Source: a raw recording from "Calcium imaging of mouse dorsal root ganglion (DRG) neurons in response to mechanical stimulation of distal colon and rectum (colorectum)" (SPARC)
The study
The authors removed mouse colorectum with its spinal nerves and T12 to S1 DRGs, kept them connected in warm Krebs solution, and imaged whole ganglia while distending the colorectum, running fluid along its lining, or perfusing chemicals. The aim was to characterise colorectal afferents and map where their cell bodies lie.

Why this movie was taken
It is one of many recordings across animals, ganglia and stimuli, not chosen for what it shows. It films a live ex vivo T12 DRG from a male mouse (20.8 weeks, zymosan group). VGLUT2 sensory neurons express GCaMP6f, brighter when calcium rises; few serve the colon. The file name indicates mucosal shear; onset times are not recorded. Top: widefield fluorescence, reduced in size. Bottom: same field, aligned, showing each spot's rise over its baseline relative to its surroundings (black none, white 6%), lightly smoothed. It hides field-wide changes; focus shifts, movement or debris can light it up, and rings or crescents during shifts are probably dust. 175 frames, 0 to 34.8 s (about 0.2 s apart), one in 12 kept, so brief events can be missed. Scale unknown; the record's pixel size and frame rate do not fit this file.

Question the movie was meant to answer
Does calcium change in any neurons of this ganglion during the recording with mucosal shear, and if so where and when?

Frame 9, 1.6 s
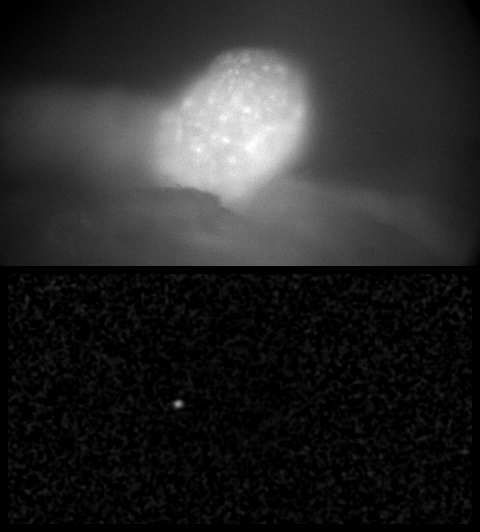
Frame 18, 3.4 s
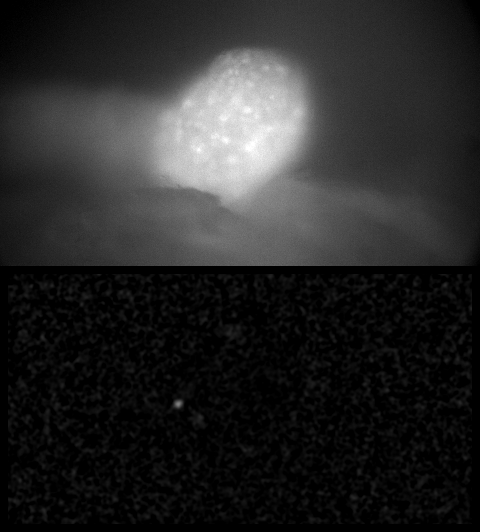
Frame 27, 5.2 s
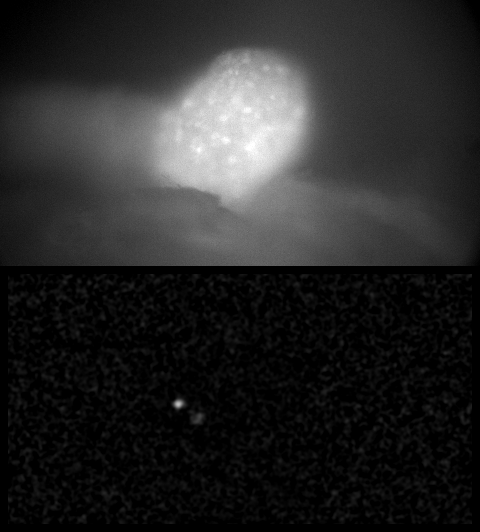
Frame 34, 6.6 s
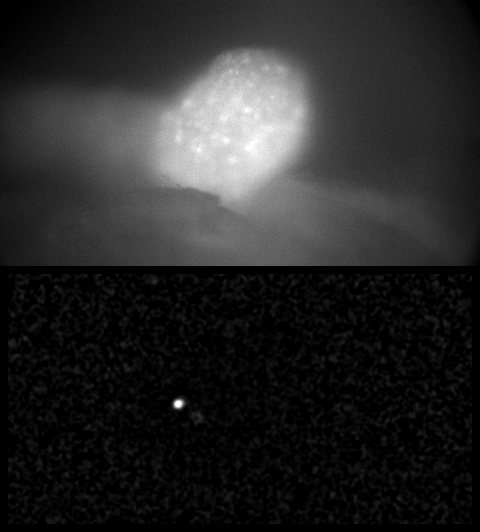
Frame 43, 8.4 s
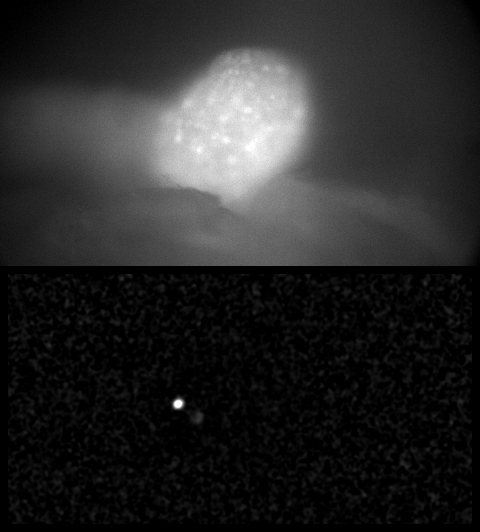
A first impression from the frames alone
One neuron changes from separate calcium bursts to a sustained plateau about twice its first peak. Seen: GCaMP6f peaks near 5% at 1.8 s and partly falls. After rebounds it passes the 6% map ceiling at 6.2 s. The notes' unclipped readings reach about 9% by 7.8 s and hold until about 10.5 s. The other bright somata stay at noise level and sharp, so this is not a focus shift. Known: mucosal colorectal afferents usually answer light stroking with a brief burst, so an active episode of about 20 s is unusually long for that class. Inference: the drive at the ending grew or was sustained, the zymosan group's afferent was sensitised, or the neuron fired spontaneously. A calcium-dependent after-depolarisation in the soma could also prolong firing. The change in pattern is secure; its cause is not.

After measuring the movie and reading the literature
Neuron firing before flow stays lit longer
One nerve cell in a mouse sensory ganglion flickered with calcium before fluid flow through the gut probably began, then stayed bright for several seconds and faded while the flow seemed to continue, but whether the flow caused this is unknown, because it was seen once and what was probably the same cell stayed silent in the one other recording of the same stimulus.

The test that would settle the cause, repeated flow with a logged onset, cannot be run here, and the one repeat available came out negative. What follows is one cell in one recording.

A neuron near the nerve-side edge of this T12 ganglion does what the first reader described. On the raw panel it rises to 8% at 1.8 s, partly falls, rebounds twice, jumps to 10% at 6.2 s, stays near 13-15% until about 12.4 s and fades by about 21 s. All phases share one source. Motion is within 0.1 pixel and nothing saturates. The plateau is 1.6-1.8 times the first peak, possibly less, since sparse sampling can blunt that peak.

Stimulus times are unrecorded, but the ganglion steps sideways at about 4.8-5.0 s in both shear movies and back at 26.5-27.0 s. I infer that this marks flow. If so, the first bursts preceded flow, and the signal died away while flow continued. The second rise begins at 4.6-4.8 s, no later than the step's midpoint, which counts against a trigger; the jump to the plateau comes 0.8-1.4 s after it, which counts for one.

The same-ganglion movies are mixed. The matched position shows activity at the start of one distension run and an event at 5.6-6.0 s, just after its first step. It is flat in the other shear run and in same-plane distension. So a rise soon after a step appears in 2 of 4 runs, but in only 1 of 2 shear runs. Of six active cells in the two shear runs, five were already active before the step, one only just. In a saline mouse one cell stays above half-maximum for 13.6 s against 10.2 s here, so long episodes are not evidence for zymosan sensitisation.

The plateau needs no special mechanism. In this preparation transients sum above 0.5 Hz and usually fuse beyond about 4 Hz, and the authors caution that large fused transients are not a reliable measure of activity. Spikes are not resolved in this plateau. Decay is 0.70 s after the first burst but 3.5-4.7 s at the end, so tapering firing or slow clearance could shape the tail, and whether drive grew depends on the decay assumed.

I judge the observation confirmed and the interpretation partly supported: the change in pattern is seen; flow drive, sensitisation and after-depolarisation are untested. The likeliest account is an intermittently active neuron that fired faster around flow onset, with trigger and coincidence about equally likely. Spontaneous DRG activity and GCaMP summation are both known, so this is a new case of a known kind.

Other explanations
1. Wholly spontaneous episode overlapping flow by chance (about 45%, the second half of the best explanation). For: pre-step activity in 5 of 6 active cells in the two shear runs; silent in the one repeat; cells active at unrelated times (Lyr1 cell 186,185 at 0-9 and 15-24 s). Against: 2 of 4 runs show a rise at this position soon after a step.
2. Ordinary mucosal afferent answering flow throughout (about 5%). Against: starts before the inferred onset, 0 of 1 repeats. Survives only if flow began before 1.6 s, or if the displacement marks something else.
3. Zymosan sensitisation (not testable: 2 zymosan animals, 1 saline). The saline T13 movie has early active cells and one episode 13.6 s above half-maximum, longer than this cell's 10.2 s, so long episodes are not zymosan-specific.
4. Slow calcium clearance or calcium-dependent after-depolarisation (contributor, about 30%, not exclusive). For: decay tau 0.70 s after burst 1 but 3.5-4.7 s at the end. With tau 3 s the inferred drive peaks at 4.8-6.8 s (6.5) and falls to 4.6 at 7-12.4 s; with tau 0.7 s it rises from 14.2 to 19.4. So growth of drive during the plateau is not established. Membrane potential was not measured.
5. Two overlapping neurons (<5%): centres agree within about 0.5 px.
6. Focus, motion or debris (<2%): checks.
7. Lyr1 and Lyr2 as one simultaneous recording, which would void the silence argument (<5%). The paper describes two-plane recording, but the 14% signal leaves no sharp or blurred trace in Lyr1, and brightness steps differ.

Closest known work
Nearest: PMC7991386 (opened). Same preparation, indicator and stimuli; its summation result explains the plateau. It describes shear responses as usually below 2 Hz and resolvable. Left as new: only one cell's sequence of pre-stimulus bursts, fused plateau and fade, of unknown cause.
PMC6513768 (opened): earlier L5-S1 version. Transients recover within 1-2 s, sum above 0.5 Hz; fluorescence is a proxy for rate above 4 Hz, but magnitude differs between neurons. Differs: spinal level; no such single-cell sequence in the passages read.
PMC6288476 (passages read): colorectal mucosal afferents are generally silent at rest and give a brief burst to light stroking. This cell, active early and for about 19 s, does not fit, so it may not be a mucosal afferent, or not a colorectal one.
PMC5898788 (passages read): in vivo DRG GCaMP6s; about 5% of unstimulated neurons show spontaneous fluctuations; unitary decay about 700 ms; intensity rises with stimulation rate. Same: spontaneous activity, summation, decay near the 0.70 s here. Differs: GCaMP6s, sciatic nerve.
PMC11017743 (parts read): spontaneous DRG activity, 31.5% of neurons after CFA v 10.2% in controls. Differs: L4, hindpaw, in vivo.

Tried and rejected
- Motion, focus, saturation, repeated frames: rejected.
- Two overlapping cells: centres and footprints match.
- Lyr1 and Lyr2 as simultaneous planes: rejected.
- Out-of-focus miss in the Lyr1 shear run: nothing at 6 and 9 px radii; in Lyr1 distension the matched position shows clear signal, narrower than in Lyr2 (sigma 1.85 v 2.76 px).
- Projection, averaging or excerpting: the trace comes from single raw-panel frames, not a maximum or averaged projection. Keeping 1 frame in 12 can miss or blunt peaks and hide spikes, and widefield haze lowers the percentages, but neither can create a 10 s rise confined to one soma. The movie starts at 0 s with the cell quiet, so earlier activity is unknown.
- Stimulus time from displacement in other animals: no clean 5 s step, so the timing applies only to this ganglion.
- Deconvolution to show that drive grew: depends on the assumed tau.
- Census: seven sites flagged in the main movie, four of them background-ring contamination, hence three cells. Cell (150,200) crosses threshold at 4.4 s, only just before the step. Two late Lyr1 distension sites at the end frame were not counted.
- Hartung and Gold 2020 not found; cited only through PMC7991386.

